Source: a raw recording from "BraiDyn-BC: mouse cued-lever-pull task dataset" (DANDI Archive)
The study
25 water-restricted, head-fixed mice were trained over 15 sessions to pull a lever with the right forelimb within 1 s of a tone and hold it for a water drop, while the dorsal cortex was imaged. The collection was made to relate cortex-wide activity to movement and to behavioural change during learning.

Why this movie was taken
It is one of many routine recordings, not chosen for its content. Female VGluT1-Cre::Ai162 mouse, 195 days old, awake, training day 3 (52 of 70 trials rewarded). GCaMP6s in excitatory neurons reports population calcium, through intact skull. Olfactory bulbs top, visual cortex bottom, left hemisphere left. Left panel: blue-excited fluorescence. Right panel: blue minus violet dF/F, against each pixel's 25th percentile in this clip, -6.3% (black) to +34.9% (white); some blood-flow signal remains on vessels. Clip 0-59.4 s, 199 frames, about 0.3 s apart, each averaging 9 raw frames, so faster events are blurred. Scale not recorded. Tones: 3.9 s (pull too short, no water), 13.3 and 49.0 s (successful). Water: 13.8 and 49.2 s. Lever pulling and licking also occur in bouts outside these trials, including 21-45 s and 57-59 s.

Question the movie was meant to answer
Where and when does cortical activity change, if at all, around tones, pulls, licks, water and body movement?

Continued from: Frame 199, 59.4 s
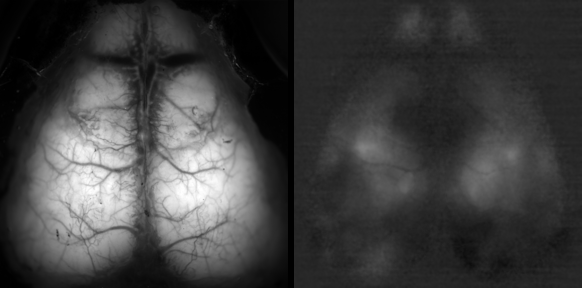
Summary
Excitatory neurons across the dorsal cortex spike in shared, shifting patterns, linked by thalamus, long-range axons and callosum, and GCaMP6s reports this as slow calcium signals. Here the cortex alternated between recruitment and troughs, and nearly every recruitment matched a pull and lick bout, whether or not a tone came. Eleven bouts, starting about every 4-5 s for most of the clip and mostly uncued, each raised frontal and somatosensory cortex on both sides within about half a second; between bouts both fell to or below reference. Frontal signal peaked about 0.8 s after bout onset and faded first, and somatosensory signal peaked at about 1.3 s and lasted as long as the lever was pulled.

The 21-45 s period held six separate bouts with pauses, each with its own rise and collapse. Two states stood apart from bouts: a midline frontal-retrosplenial pattern (2.4-2.7 and 47.4-48.0 s) and a brief, bilateral frontal burst at 48.6 s, twice the height of most other frontal peaks. The veins lightened at each bout onset without sideways displacement of the brain, so blood or depth changes with movement are likely.

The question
Yes: activity changes clearly and mainly with movement. Somatosensory, frontal, retrosplenial and visual signals were higher during bouts than outside, and limb fields followed the body-movement sensor closely (correlation about 0.75 over 2 s steps). Licking best explained anterior frontal signal, and pulling best explained forelimb and hindlimb signal; in a rest recording of this mouse, pulls without licks raised limb fields but not lateral frontal cortex. The tones left no visible response of their own: at 13.3 s nothing changed until the pull and water at 13.8 s, while at 3.9 and 49.0 s frontal cortex was already active. A water response cannot be separated from pulling and licking. The left forelimb focus was clear in the 49.1 s and last bouts, weak or absent in others, and reversed at 44-45 s, so most activity is bilateral. With three trials and coarse timing, cause and effect remain open.

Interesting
1. Frontal cortex peaked before or together with somatosensory cortex in all eleven bouts, and fell when licking stopped even if pulling went on (36-37, 40-41.6 s). Frontal drive to the tongue followed by limb feedback would explain this. Confidence is moderate, as licks and pulls overlap; visual timing varied too much to call it a sweep. Image bouts with licks or pulls blocked, at full frame rate, and silence frontal cortex.

2. The 48.6 s burst lasted only about 0.7 s, against 1.5 s or more for other frontal rises, and the same mouse shows similar bursts at rest without lever or lick events. It may be a spontaneous, possibly epileptiform, discharge like those described in some other GCaMP6 lines (PMC5604087), or a lick-related volley. Confidence that it is a distinct event is high, in its nature low. Record field potentials and compare littermates without GCaMP.

3. The olfactory bulbs trailed the bouts, low at onset and peaking about 2.6 s later, far enough from chance alignment to trust in this clip. Sniffing after licking could drive them; the blood-flow reference barely changed there. Confidence in the delay is good, in the cause low. Record respiration, and image a calcium-insensitive fluorophore.

